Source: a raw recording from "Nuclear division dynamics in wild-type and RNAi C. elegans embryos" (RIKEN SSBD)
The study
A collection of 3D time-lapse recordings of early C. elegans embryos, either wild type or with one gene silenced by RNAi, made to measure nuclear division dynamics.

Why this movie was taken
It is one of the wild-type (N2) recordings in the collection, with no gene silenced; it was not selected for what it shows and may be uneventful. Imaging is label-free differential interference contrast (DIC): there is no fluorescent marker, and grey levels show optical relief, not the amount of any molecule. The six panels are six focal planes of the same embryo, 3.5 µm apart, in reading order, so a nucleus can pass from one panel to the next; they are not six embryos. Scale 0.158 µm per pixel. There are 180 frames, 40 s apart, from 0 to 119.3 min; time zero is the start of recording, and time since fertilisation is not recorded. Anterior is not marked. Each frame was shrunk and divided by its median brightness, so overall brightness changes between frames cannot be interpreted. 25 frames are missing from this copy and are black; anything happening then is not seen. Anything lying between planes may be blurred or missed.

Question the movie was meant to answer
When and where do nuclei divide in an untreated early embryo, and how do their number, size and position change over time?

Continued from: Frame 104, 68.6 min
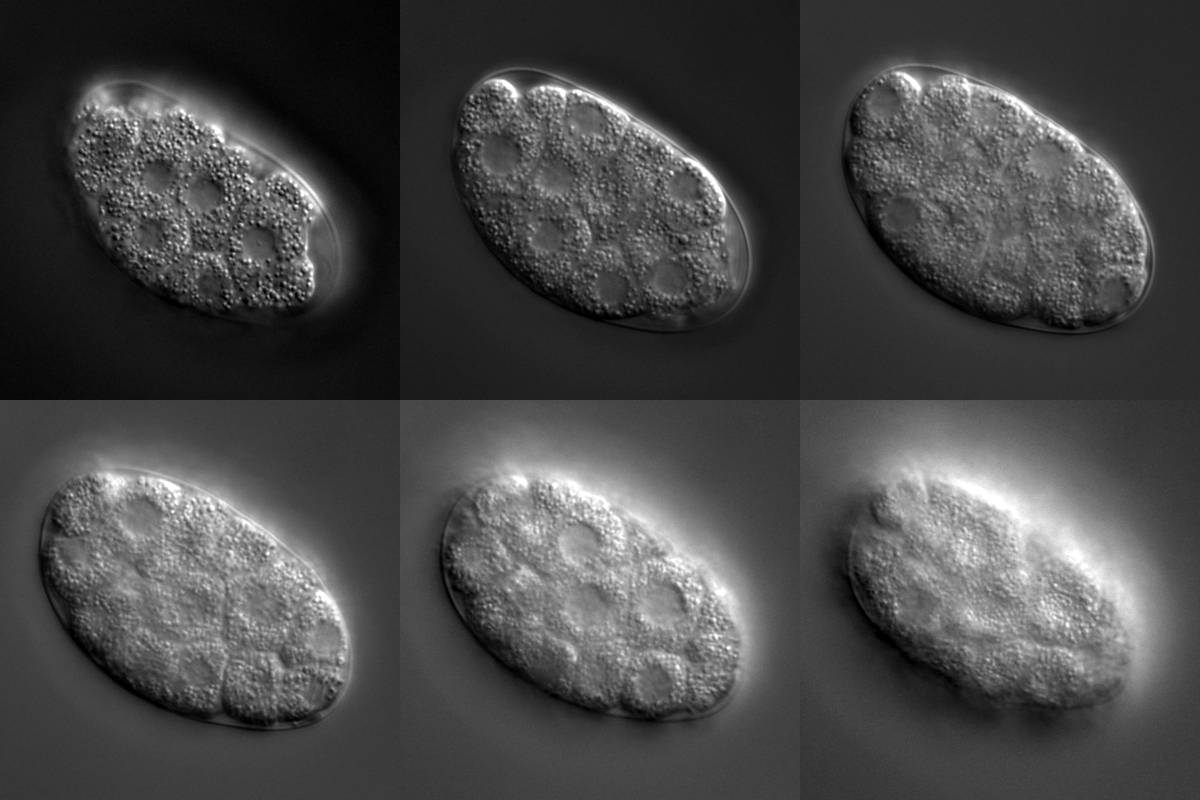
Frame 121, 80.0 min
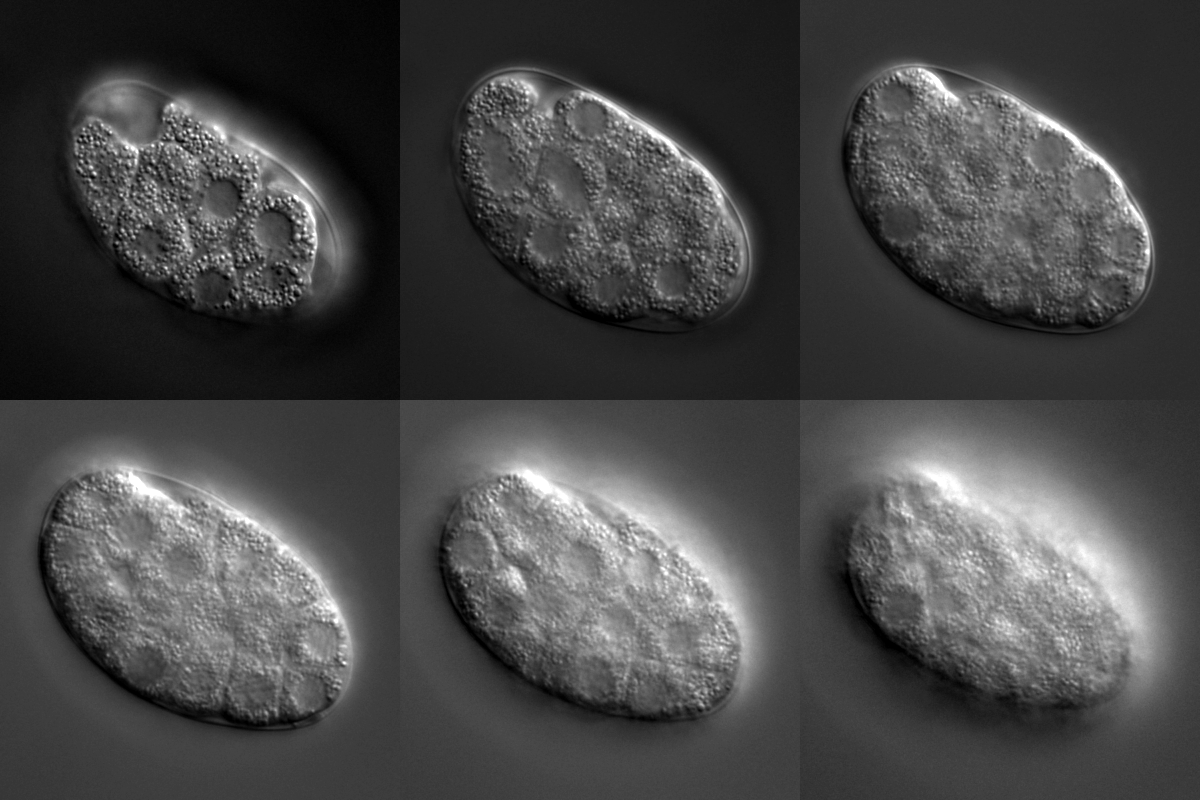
C's daughters now enter mitosis while the AB lineage remains in a long interphase, and MS's daughters have divided in between. Deep in the embryo, the MS-daughter nuclei that were sharp at 68.6 min lose their outlines by 71-73 min, and smaller clearings appear near them by 76-80 min. These cells therefore divide about 18-20 min after birth, although their furrows are not resolved.

C's two daughters, at the shallow posterior end, keep large round nuclei through 78.6 min. At 80.0 min these are broader, elongated and granule-edged, suggesting envelope breakdown about 21 min after their birth. Posterior cells also round, and the cleft and gap beneath the posterior shell deepen, consistent with rising mitotic tension. Shallow AB nuclei farther forward enlarge and stay bounded throughout.

Ea and Ep stay in interphase, with bounded nuclei that each shift about 3 µm from the ventral side toward the embryo's core, while ventral AB nuclei hold their places. This is probably the start of gastrulation, which elsewhere begins near the 26-cell stage with Ea and Ep moving inside [PMC3583717]. One of P3's daughters keeps a bounded nucleus at the posterior tip.

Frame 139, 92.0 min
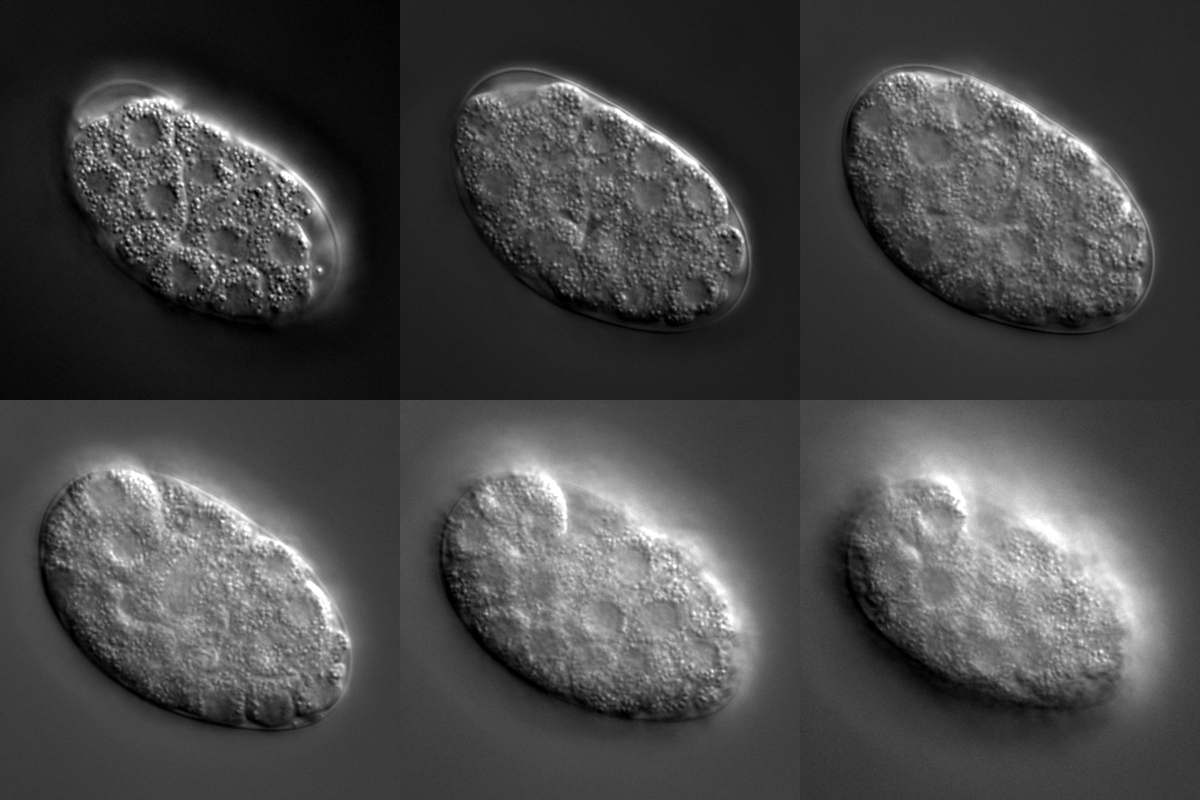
The AB lineage has finished another round of division, several minutes after C's daughters divided at the posterior end. C's daughter nuclei vanish at 80.7-81.3 min and small nuclei re-form there by 83.3-84 min. The large AB nuclei, from mid-body to the anterior tip, are still bounded at 84 min and mostly at 86 min while their cells bulge apart. They fade around 87 min, and by 89.3-90 min smaller cells with small nuclei replace them. AB's entry near 86 min comes about 25 min after the last one, a marked lengthening of its cycle. If all AB and C cells divided, the embryo has about 44 cells, but overlap prevents counting.

Ea and Ep stay in interphase through this whole wave and keep moving in. By 90-92 min Ep's nucleus has passed from about 7 µm off the midline at 69 min to about 1 µm, and one plane shallower; Ea's has moved similarly to about 2 µm. Ventral AB nuclei shift little before dividing, so cell ingression explains this better than a roll. Deep on the ventral side, a rounded posterior group, probably including a P3 daughter, becomes set off by a persistent cleft, as neighbours perhaps rearrange over the ingressing cells. Other causes, such as mitotic rounding, remain possible.

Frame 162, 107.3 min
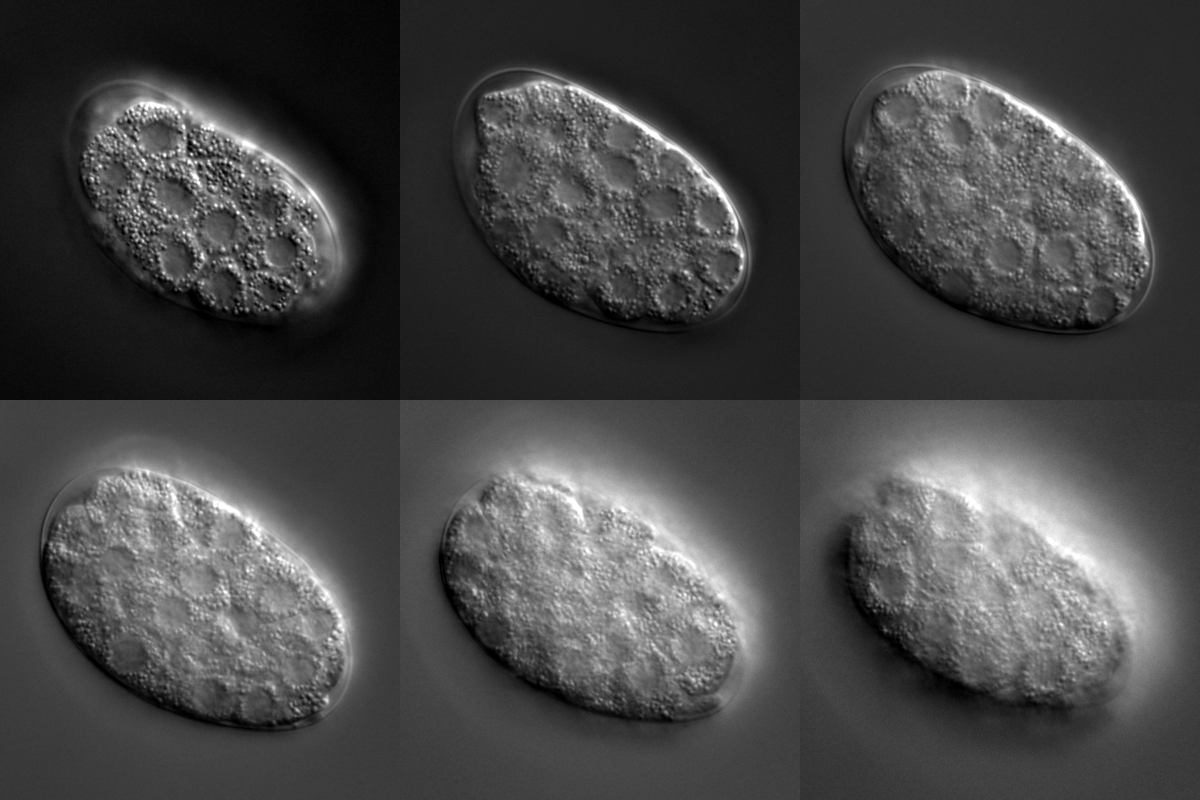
The AB lineage is in another long interphase. From 92.0 to about 104.6 min, the shallow nuclei grow from small clearings into large, sharply bounded ones as import and probable S phase proceed, and no wave of envelope breakdown sweeps through them. The previous AB entries, near 44, 61 and 86 min, were about 17 and then 25 min apart, and 21 min after the last most nuclei are still intact. In other embryos, AB cycles also lengthen as cells get smaller [PMC4309120], partly because S phase slows. At 107.3 min some posterior-most nuclei, probably C's granddaughters, look broader and fainter-edged, and posterior cells draw back from the shell, so mitosis may be approaching there.

Ep's and then Ea's bounded nuclei are lost from the core at about 92-95 min, so the E daughters have probably entered mitosis about 40 min after birth. That fits the long 40-42 min cycle recorded for Ea and Ep elsewhere [PMC4152275], although no furrow is resolved. A cell beside the deep posterior-ventral cleft rounds up at 97-99 min, perhaps an MS granddaughter. The cleft shrinks from about 100 min and is mostly closed by 107.3 min, so neighbouring cells have spread together or divided. A rounded cell at the anterior tip keeps a bounded nucleus and is probably AB.

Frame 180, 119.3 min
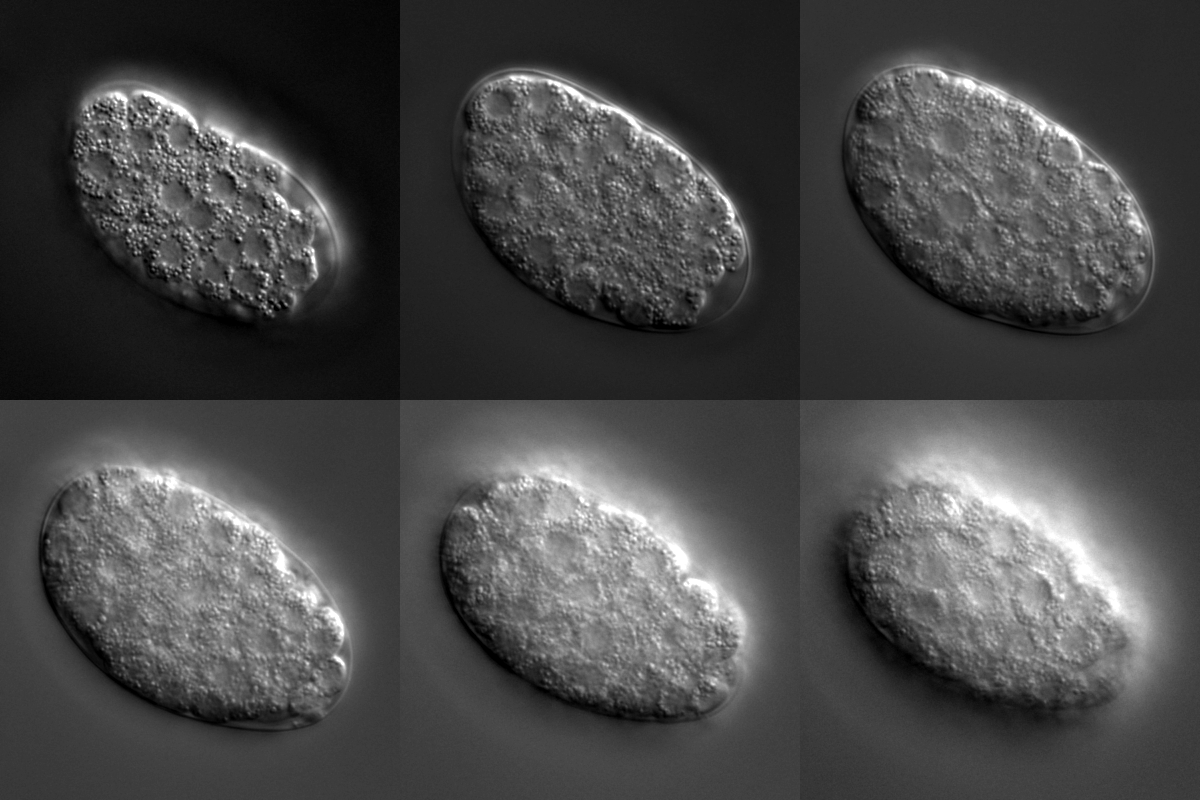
The AB lineage has completed another mitotic round after its long interphase, and many of its daughters are already back in interphase. At 109.3 min, large bounded nuclei remain in the shallow layer while posterior cells pull back from the shell. By 111.3 min several are less distinct and clefts cut between cells, yet some nuclei stay sharp both in the anterior half and farther back, so entry is staggered. Rounded, smaller cells dominate at 113.3 min, and more small bounded nuclei fill this layer by 117-119 min, as expected when envelopes rebuild. Entry about 24 min after the 86 min wave matches the previous interval, so the slower cycle persists rather than lengthening again. If every AB cell divided, the lineage has 64 cells and the embryo more than 80, but overlap prevents counting.

Cells refill the posterior gap as an anterior one opens. Deep along the anterior ventral flank, a notch appears from about 113 min and persists as shallow cells relax, suggesting rearrangement or incomplete packing beyond mitotic rounding; its position is far from the posterior cleft seen while the E cells moved in. Some large middle-plane nuclei remain bounded, although their identities are uncertain.

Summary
The untreated zygote divides its existing cytoplasm on lineage-specific clocks, so its cells and nuclei become smaller without growth. Its pronuclei met by 0 min, and an unequal first cleavage gave AB and P1 by 6.7 min. AB divided at about 19 min and P1 by 21.3 min. Shell confinement and spindle skewing probably produced the four-cell diamond. ABa and ABp entered mitosis near 30 min on tilted spindles, EMS followed at about 36 min, and P2 divided by 39.3 min.

Each cycle repeated the same sequence: nuclei grew, envelopes broke down, cells rounded and cleaved, then nuclei re-formed as cells flattened. Later AB entries fell near 44, 61, 86 and 110 min. MS and E divided at 54-55 min, C at about 58 min, P3 probably at 62-64 min, MS's daughters from about 72 min and C's daughters at 81-83 min. Ea and Ep stayed in interphase for about 40 min and moved inward, the likely start of gastrulation. By 119.3 min small bounded nuclei filled the shallow layer. From other work, PAR polarity creates the early size and timing differences and P2 signals to its neighbours; DIC showed neither molecule nor signal.

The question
Partly answered. Division times and places are clear to eight cells: AB before P1, then ABa/ABp, EMS and P2 (6.7, 19.3, 21.3, 30.0-32.7, 36.7 and 39.3 min). Later AB rounds are timed by furrows or small new cells in the shallow layer (46.7-48, 62-63, 87-89 and about 112-114 min). My counts after about 12 cells assume complete rounds.

Nuclei start small after division, enlarge through interphase and lose their edges at mitosis. ABa and ABp nuclei reach about 7 µm across at 27-28 min, shallow nuclei about 4 µm at 78 min, and the newly re-formed ones at 118.7-119.3 min about 2.4 µm. Nuclei also move across planes, especially at 40-42 min. Overlap, plane spacing and missing frames leave D and P4 hard to tell apart and the furrows of the MS and E daughters unseen.

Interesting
1. The AB clock slows in a step. Entries are about 14-15 min apart until 44 min, then about 17, and then about 25 and 24 min. Replication slowing in smaller cells could explain this, but size alone predicts a gradual change. I am fairly sure of the pattern, not the cause. Labelled histones and PCNA, in embryos of altered size, would test it.

2. The eight-cell embryo rolls at 40.0-41.3 min, as dorsal nuclei rise and P3 sinks. Chiral cortical flow or relaxation after P2's division could drive this. I am moderately sure of a roll; sliding may add to it. Tracking nuclei and myosin in 3D, with and without compression or myosin inhibition, would separate these.

3. Ea and Ep nuclei move 5-6 µm from the ventral side toward the midline between 69 and 92 min, while ventral AB nuclei hold their places, and a posterior-ventral cleft opens nearby. I am fairly sure this is ingression, since both cells also skip an AB round as E daughters do elsewhere [PMC4152275]. A separate anterior deep notch after 113 min is unexplained. Membrane and lineage markers would show whether the cleft marks neighbours closing over the E cells.

